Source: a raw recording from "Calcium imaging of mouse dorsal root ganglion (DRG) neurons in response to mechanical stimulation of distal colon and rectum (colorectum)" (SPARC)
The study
Colorectum, spinal nerves and attached T12 to S1 DRGs were removed together and kept in 32–34°C Krebs solution. The colorectum was stimulated mechanically (distension, mucosal shear), then chemically, while one whole DRG was imaged, to characterise colorectal afferents and locate them among the ganglia.

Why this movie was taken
It is one of many recordings, not selected for its content, and may be uneventful. It shows the T13 DRG of a 29.9-week female, saline group. VGLUT2 sensory neurons express GCaMP6f (brighter when calcium rises); only a small share of a ganglion's neurons serve the colon. The stimulus, inferred from the file name, is probably graded distension (steps from 15 to 60 mmHg); onset times are not recorded. Top: widefield fluorescence, reduced in size. Bottom: same field, aligned, each spot's rise over baseline relative to its surroundings (black none, white 4%), lightly smoothed in space and time; it hides field-wide changes, and movement, focus shifts or debris can light it up. Rings or crescents there are probably dust. 175 frames, one in 12 of 2100, so brief events can be missed. No time stamps (complete recordings in the series last about 30–35 s); scale unknown.

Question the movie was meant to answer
Do any neurons in this ganglion change their calcium signal during the probable distension, and if so, where and when?

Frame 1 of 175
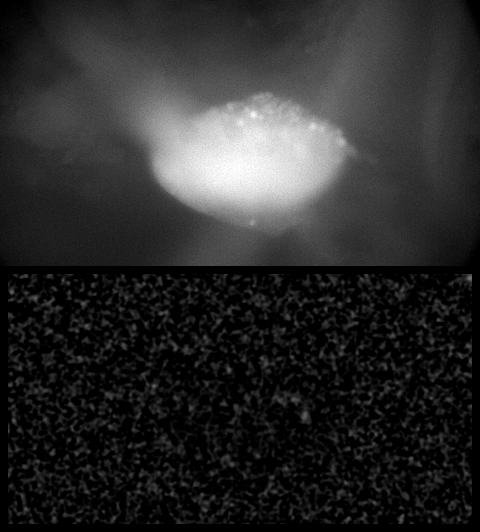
The T13 ganglion holds the cell bodies of sensory neurons whose axons split, one branch running out to the body and the other into the spinal cord. Most are expected to serve skin, muscle and other targets, so only a few should be colorectal afferents. In such afferents, stretch of the gut wall opens mechanosensitive channels at the endings, and the resulting spikes travel up the spinal nerve. When spikes invade the soma, voltage-gated calcium channels open and GCaMP6f brightens, rising quickly and decaying over hundreds of milliseconds or longer. The probable distension steps therefore test which somata are wired to the colon, and whether they have low or high pressure thresholds.

At this point the ganglion looks to be at rest. VGLUT2 neurons give it a strong baseline glow, with round somata resolved along one margin and the deeper ones merged into haze; the paler bands leaving it are probably nerve and roots. A few somata are brighter, which could mean more GCaMP6f, higher resting calcium or better focus, and doesn't by itself show firing. The rise map is almost all noise. A faint patch within the ganglion, toward the end with the bright marginal cells, is too weak to call a response.

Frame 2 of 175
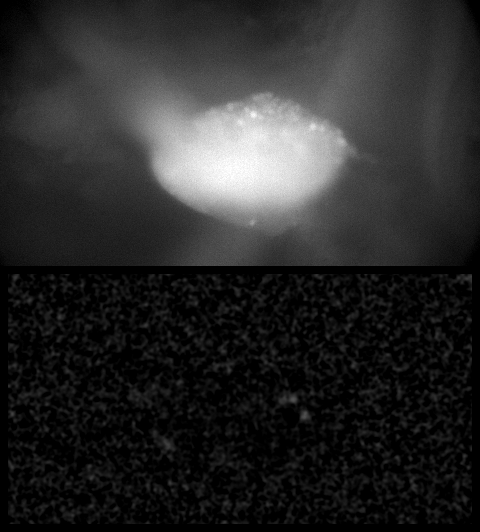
The ganglion still looks mostly at rest, and no soma has clearly started to fire. The weak patch I noted at the start now resolves into three compact spots just inside the margin, between the bright marginal cells: a touching pair on the marginal side and a third slightly deeper. They have stayed in the same place while the noise around them has fallen, probably because more frames are now averaged, so they are less likely to be chance flicker than I first thought.

They could be a few slightly deep neurons whose calcium is already above its own baseline, perhaps from ongoing spiking. But they are raised by only about 1% in the rise map, too little to see in the raw image. The dark area they border exists only in the rise map: the raw fluorescence shows no dark disc there, so it marks tissue at or below its own baseline rather than an obvious dust shadow. I wouldn't yet call them active cells. A fainter smudge near the nerve-side edge could be a small shift of the tissue outline. None shows the sharp rise and decay expected of a stretch response.

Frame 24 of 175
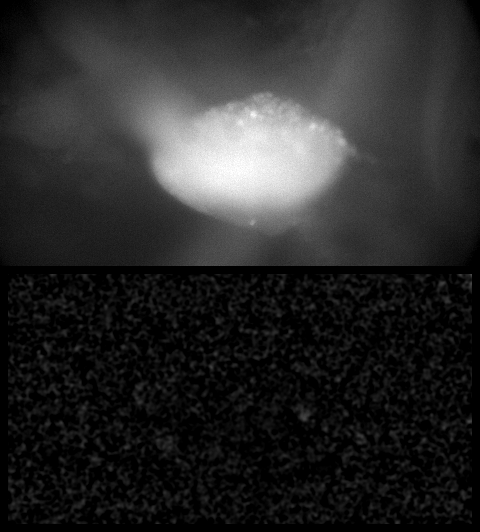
Most of the ganglion stays quiet over what is probably about four seconds: the bright marginal cells hold the glow they started with, and no soma shows a sharp calcium rise. Of the spots just inside that margin, the pair on the marginal side sank into the noise, mostly within the first three seconds or so, while the deeper one held near its starting level. The smudge at the nerve-side edge only waxes and wanes.

Because neighbours a soma's width or two apart behave differently, one drifting shadow or one slide of the tissue can't explain all of them. In the pair, a signal that starts raised and then decays fits neurons that were firing when the recording began and then stopped, though with no onset in view, uneven bleaching can't be ruled out.

Nothing has started to respond. Distension may not have begun, or the pressure may still be below threshold. It may also reflect the wiring: in other mouse work, muscular, stretch-sensitive colonic afferents are commoner in the pelvic pathway (lumbosacral DRGs) than in the splanchnic pathway, which T13 serves [PMC6288476].

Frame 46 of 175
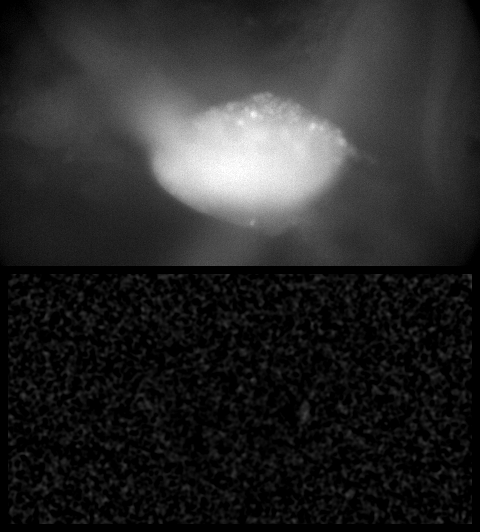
The ganglion's neurons remain quiet, probably about eight seconds into the recording: no soma rises sharply above its baseline, and the bright marginal cells keep the same glow. The deeper weak spot just inside that margin is still there, flickering around a steady low level. It sits on the flank of a bright soma that lies slightly deeper than the marginal row, so it could be that cell's own fluorescence.

GCaMP6f usually decays within a second or so of a short burst, so a single burst can't explain a signal this long. A slowly adapting afferent firing throughout could, and so could a steady resting glow that will later bleach, but I see no onset or stepwise growth, so the spot isn't good evidence of a stretch response.

The smudge at the nerve-side edge briefly lengthened into a streak along the ganglion's outline, then sank back into the noise. That shape suggests slight tissue movement rather than a firing soma. Whether the movement came from distension can't be told.

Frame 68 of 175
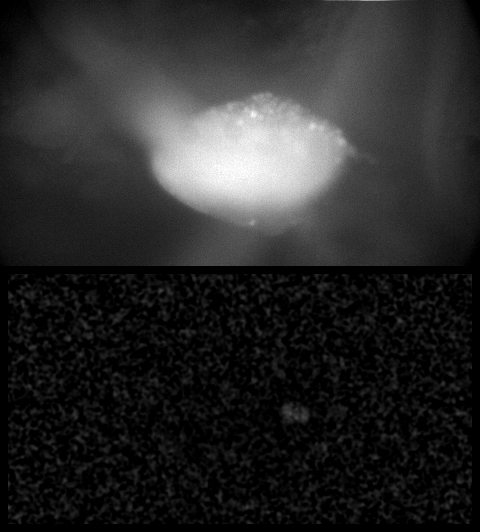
A deep neuron beside the bright soma has probably raised its calcium. Early in this interval the weak signal just inside the margin widened because a second site, adjoining the old spot, came on. Its raw fluorescence stepped up by about 1.7% relative to its surroundings over roughly a second, at probably eight to ten seconds, and has stayed up since without moving.

A rise within a second followed by a plateau is what GCaMP6f would show if spikes kept invading one soma, as in a slowly adapting afferent during a held pressure step. The site is wider than a marginal soma, so if it is a cell it is large or, more probably, deep and blurred by scattering. The old spot beside it holds or dims slightly, so the patch looks broad and mottled because two sources lie side by side rather than because one outline is shifting. The local brightness gradient is too shallow for the ganglion's small movements to produce the step. Debris lifting away from this spot remains possible, and without a stimulus time spontaneous firing would look the same.

The marginal cells show no clear response, so probable distension has recruited none of them so far.

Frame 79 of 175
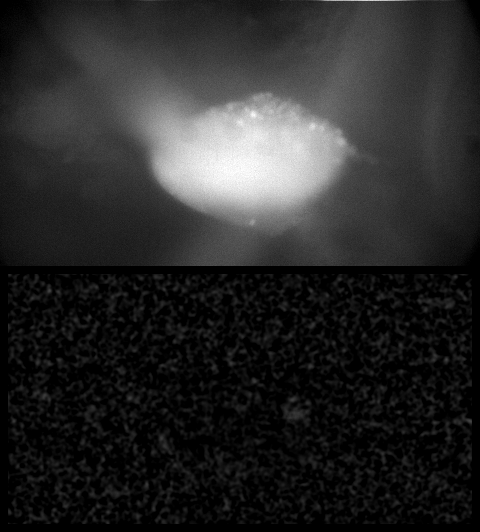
Another soma may be starting to raise its calcium over what is probably the last half second of this two-second interval. A small, compact signal is emerging on the marginal side of the established patch, at the place where one of the pair seen at the start had faded; it stands about halfway up an ongoing rise. Until then it was at its baseline, so if it is the same neuron, it had been silent for most of the recording so far. The rise is too new to call.

The patch itself hasn't built further. Its newer part keeps most of its raised level, and the older part beside the bright soma dims slowly, so the apparent flattening and spreading come from noise on two weak neighbouring signals. A cell still firing steadily would look like this, though the stimulus can't be timed.

The faint smudge close to the nerve-side edge is visible again. It has been there on and off since the first frames, so slight tissue movement or noise explains it better than a firing cell. The bright marginal cells keep their baseline glow.

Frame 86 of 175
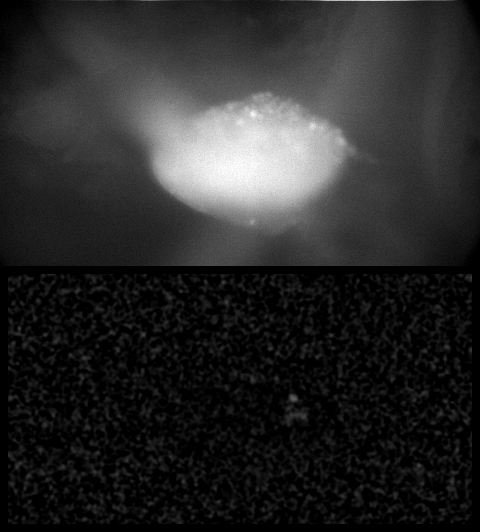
One neuron has probably begun to fire. The compact, round spot on the marginal side of the old patch is now clear and about as wide as a single soma. Counting the faint start just before the last note, it took about a second to come up, reached its plateau within the first few tenths of a second of this interval, and has held one place and outline for about a second. That is what GCaMP6f would show if spikes kept invading one soma, as in a slowly adapting stretch afferent during a held pressure step.

The rise is about 2.5% in the raw fluorescence relative to the surroundings, too small for the eye but well above the noise. The ganglion moves by less than half a soma's width and brightness changes gently here, so movement explains little of it. In another recording of this ganglion at a different focal depth, a soma-sized spot at the matching place fluctuates by several per cent, which also favours a real neuron over noise.

Without a known onset, spontaneous firing is equally possible. The same place was raised when recording began, which suggests a cell that fires in episodes. The smudge at the nerve-side end has faded, and elsewhere the neurons remain quiet.

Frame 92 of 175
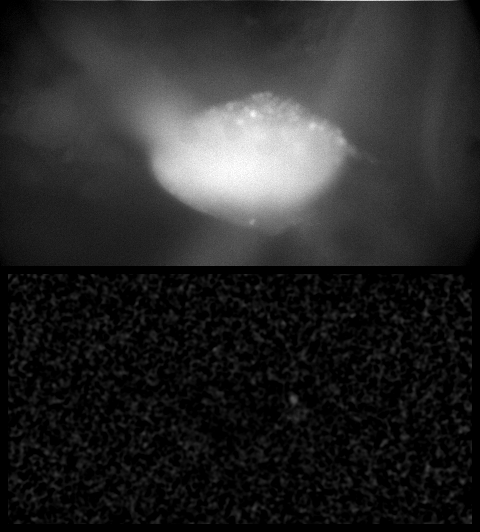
The probable neuron still holds its raised calcium signal, about a second after the last note and roughly two and a half seconds after it began to rise. Its compact spot has stayed in the same place at about soma size and sits on a plateau, flickering without a clear step up or down. A short burst would probably have decayed noticeably by now, so spikes are probably still reaching the soma, as in a slowly adapting afferent or one firing spontaneously.

Meanwhile the patch beside it is weaker, mostly because its older part, next to the bright soma, keeps dimming slowly, while the newer part stays above its earlier level. The signals don't change together, so separate sources explain them better than a single shifting shadow. The slow dimming could be bleaching, falling calcium or a gradual focus change in that bright soma. Although a 2–2.5% change is too small to see in the raw image, that is no evidence against a real response.

No other neuron has clearly joined in, so nothing here suggests recruitment of a large group of colonic afferents.

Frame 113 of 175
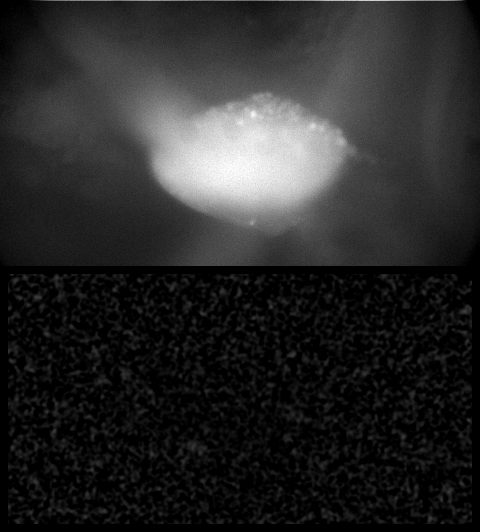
The probable neuron has lost its raised calcium signal, probably four seconds after the last note. Its spot held for about a second and a half, dipped, came back at the same place for about half a second and then sank into the noise. The whole episode, from half-rise to half-fall, lasted about five to six seconds. Spiking probably faltered, resumed and then stopped: each fade took little more than half a second, as GCaMP6f can after spikes cease.

A stretch afferent released from a pressure step would look like this, and so would a spontaneous episode. In related lumbosacral recordings each step lasted five seconds, but both low- and high-threshold muscular afferents kept responding at the higher steps [PMC6513768]. If pressure is still climbing here, falling silent fits a stretch afferent less well.

A second, broader patch came up deep in the ganglion, toward the nerve-side end, held for about three seconds and then thinned. Its rise is only about half a per cent and its outline soft. Scattered light from a buried neuron is possible, as is the ganglion's slow drift. No marginal neuron clearly responds.

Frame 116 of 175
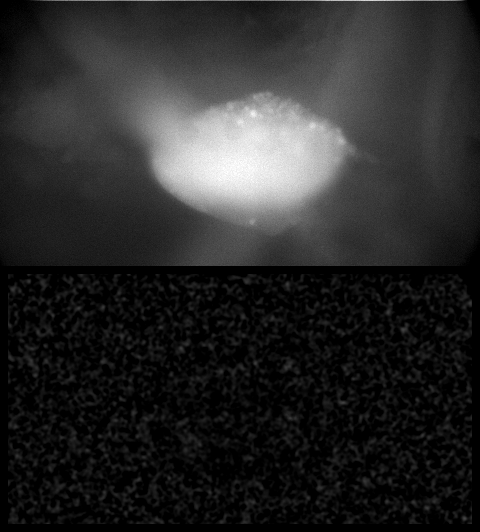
The ganglion's neurons are quiet over what is probably about half a second. No soma flashes, and the bright marginal cells keep their baseline glow. The probable neuron shows no clear return: the faint flecks around its position are no stronger than flicker elsewhere. Its spiking has probably not resumed strongly enough to see here, but the silence can't distinguish an adapted or released stretch afferent from a spontaneously firing one that paused.

The broad patch deep toward the nerve-side end has thinned into a loose haze with no fixed outline. A buried neuron whose calcium was being cleared slowly could fade like this, but gradual tissue drift remains at least as likely for so soft and weak a signal. No new cell has been recruited, so there is still no response that can be tied to distension.

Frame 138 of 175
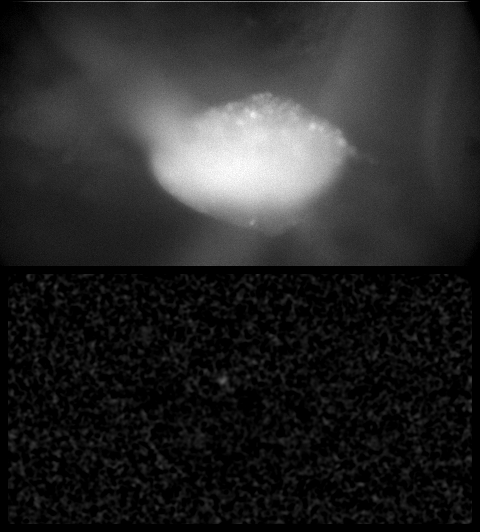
A second soma-sized site has probably started to raise its calcium. For the first two seconds or so of this interval the ganglion stays quiet. Then a compact spot comes up among the marginal cells toward the nerve-side end, away from the earlier neuron. Its raw fluorescence climbs by about 1.6% relative to its surroundings, gradually over about a second and a half, and it has just reached that level.

Such a rise fits spikes building up in one soma, perhaps a stretch afferent reaching its threshold at a higher pressure, but spontaneous firing would look the same. The spot sits among bright cells, where brightness changes steeply, and the recorded position of the ganglion jumps by a fraction of a soma's width several times in this interval. The rise is smoother than those jumps and doesn't follow them, so movement may distort its size but probably doesn't create it. A plateau or decay is still needed to support it.

The earlier neuron shows no clear return, and the broad deep patch has mostly sunk into the noise. No group of neurons has been recruited.

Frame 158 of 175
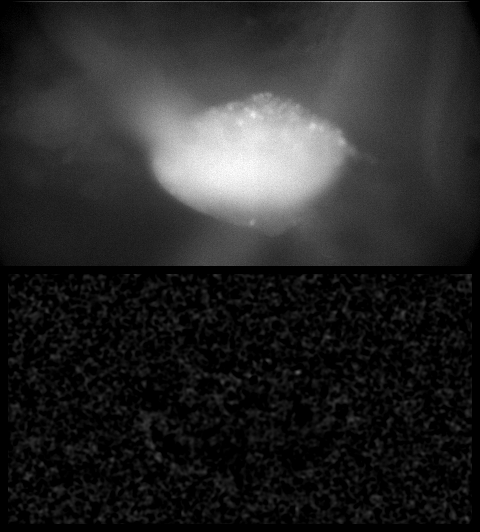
The second neuron's calcium signal has probably held a plateau for most of this interval, about three to four seconds, and is only now beginning to decline. It stayed at one place near 1.5% in the raw fluorescence, with a brief dip, while the recorded position of the ganglion jumped once near the start. A cell-sized rise that persists through such a jump isn't simply a moved cell edge, so spikes probably kept reaching this soma. In the rise map it is now hard to pick out, because specks have appeared along the edges of the neighbouring marginal cells.

Those specks arrived together with a thin line along the curved edge at the nerve-side end and a fainter one along the opposite end. They follow a slide of the whole ganglion by less than a tenth of a soma's width, toward the margin opposite the resolved cells, at a step in the recording's own image alignment. They trace tissue outlines, not recruited afferents.

Whether distension caused any of this movement can't be told from the recording.

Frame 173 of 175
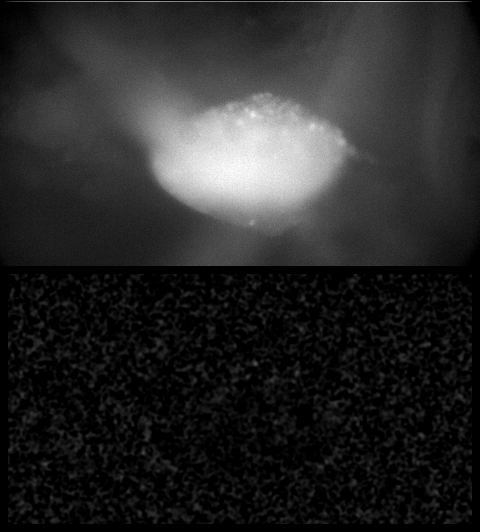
The second neuron's calcium signal fades over what is probably the last two and a half to three seconds. It falls to about half its plateau within the first second or so, lingers, and by now is close to its baseline. From half-rise to half-fall its episode lasted about six seconds, much like the earlier neuron's. Such a slow fade suggests spiking that tapered off rather than one abrupt stop, though slow drift of the focus could add to it. The earlier neuron shows no clear return.

The thin line along the nerve-side edge, with a darker zone just inside it, persists through most of the interval and is weaker now; a fainter line runs along the opposite end. Both mark the same tiny slide of the whole ganglion across its long axis, so they brighten one whole margin, including parts of both ends. The flecks among the marginal cells are smaller than somata and are probably their shifted edges.

Near the end of the recording, two soma-sized sites have had a rise and a fall of seconds each and a deeper one has stepped up. None can be tied to distension, and no large group of neurons has responded.

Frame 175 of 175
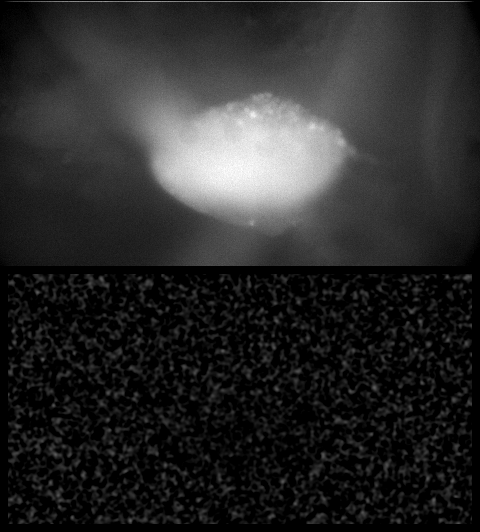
The ganglion's neurons end the recording quiet: over probably the last third of a second, no soma brightens, the two soma-sized candidates don't return, and the bright marginal cells show no new rise. A tiny fleck among them persists for one more sampled frame and is then lost. It is smaller than a soma, so I wouldn't read it as spiking.

The nerve-side edge line, with its dark inner zone, shows again just before the end. Its disappearance in the last frame doesn't show that the tissue has settled, because flicker rises across the whole field, probably because fewer frames are averaged there, and would hide so weak a line.

The answer to the question is therefore partial: a few sites in T13 probably changed their calcium signal, one after another, but nothing shows that distension caused it. Pressure timing is unknown, and other brief, deep or sub-1% calcium signals could have been missed.

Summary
Colonic afferents turn stretch of the gut wall into spikes that travel through spinal nerves to T13 somata, where calcium entry should brighten GCaMP6f. Most T13 neurons probably serve other targets. Times assume a 30–35 s recording. The bright marginal somata showed no clear response. Just inside the margin, three weak spots were raised at the start; two faded mostly within the first three seconds or so. At about 8–10 s (frame 49) a site beside a bright deep soma stepped up by about 1.7% and stayed raised. At about 13–15 s (frame 78) a soma-sized spot, where one early spot had been, rose by about 2.5% and stayed up for 5–6 s, until about 18–22 s (frame 109), with one dip. A second, among marginal cells toward the nerve-side end, rose by about 1.6% at about 22–26 s (frame 131), held, and faded from about 27–32 s, close to baseline by frame 174. Late edge lines came from a slide of the ganglion by less than a tenth of a soma's width. No large group was recruited.

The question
The movie answers this only partly. Two soma-sized sites probably changed their calcium signal: one just inside the margin (frames 78–109) and one among the marginal cells nearer the nerve (frames 131–164). A deeper, broader site stepped up at frame 49 and is less certain, since lifting debris could do the same. The changes are too small for the eye but present in the raw fluorescence, single-signed and fixed in place, and mostly too large for the measured movement. The first also matches a spot that fluctuates by several per cent in another recording of this ganglion at a different focal depth. Whether distension caused any of them is unknown: stimulus onset isn't recorded, and spontaneous firing would look the same. Frames 24, 46 and 116 show the ganglion otherwise quiet. Silent colonic afferents, brief transients between sampled frames, deep cells and field-wide changes can't be excluded.

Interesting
1. The two neurons were active one after the other for about 5–6 s each, near the five-second pressure step of related lumbosacral work. There, though, both low- and high-threshold muscular afferents kept responding at the higher steps [PMC6513768], whereas the first neuron here fell silent mid-recording. Spontaneous episodes therefore fit at least as well as a ladder of thresholds. Confidence is low. Repeated distensions with logged pressure, and recordings without distension, would separate these.

2. The first neuron's place was raised when recording began (frames 1–10), fell to baseline, and rose again at frame 78. If one cell made both, it fires in episodes. The level before the recording is unknown. A longer recording, confocal or two-photon imaging to isolate the cell, and retrograde labelling from the colon would test this.

3. A few marginal somata stayed brighter than their neighbours throughout (frames 1–175). The difference is clear, its cause isn't: GCaMP6f level, resting calcium, focus or poor health. A calcium-insensitive reference dye, a viability stain, and calcium removal followed by later ionophore calibration would separate these.

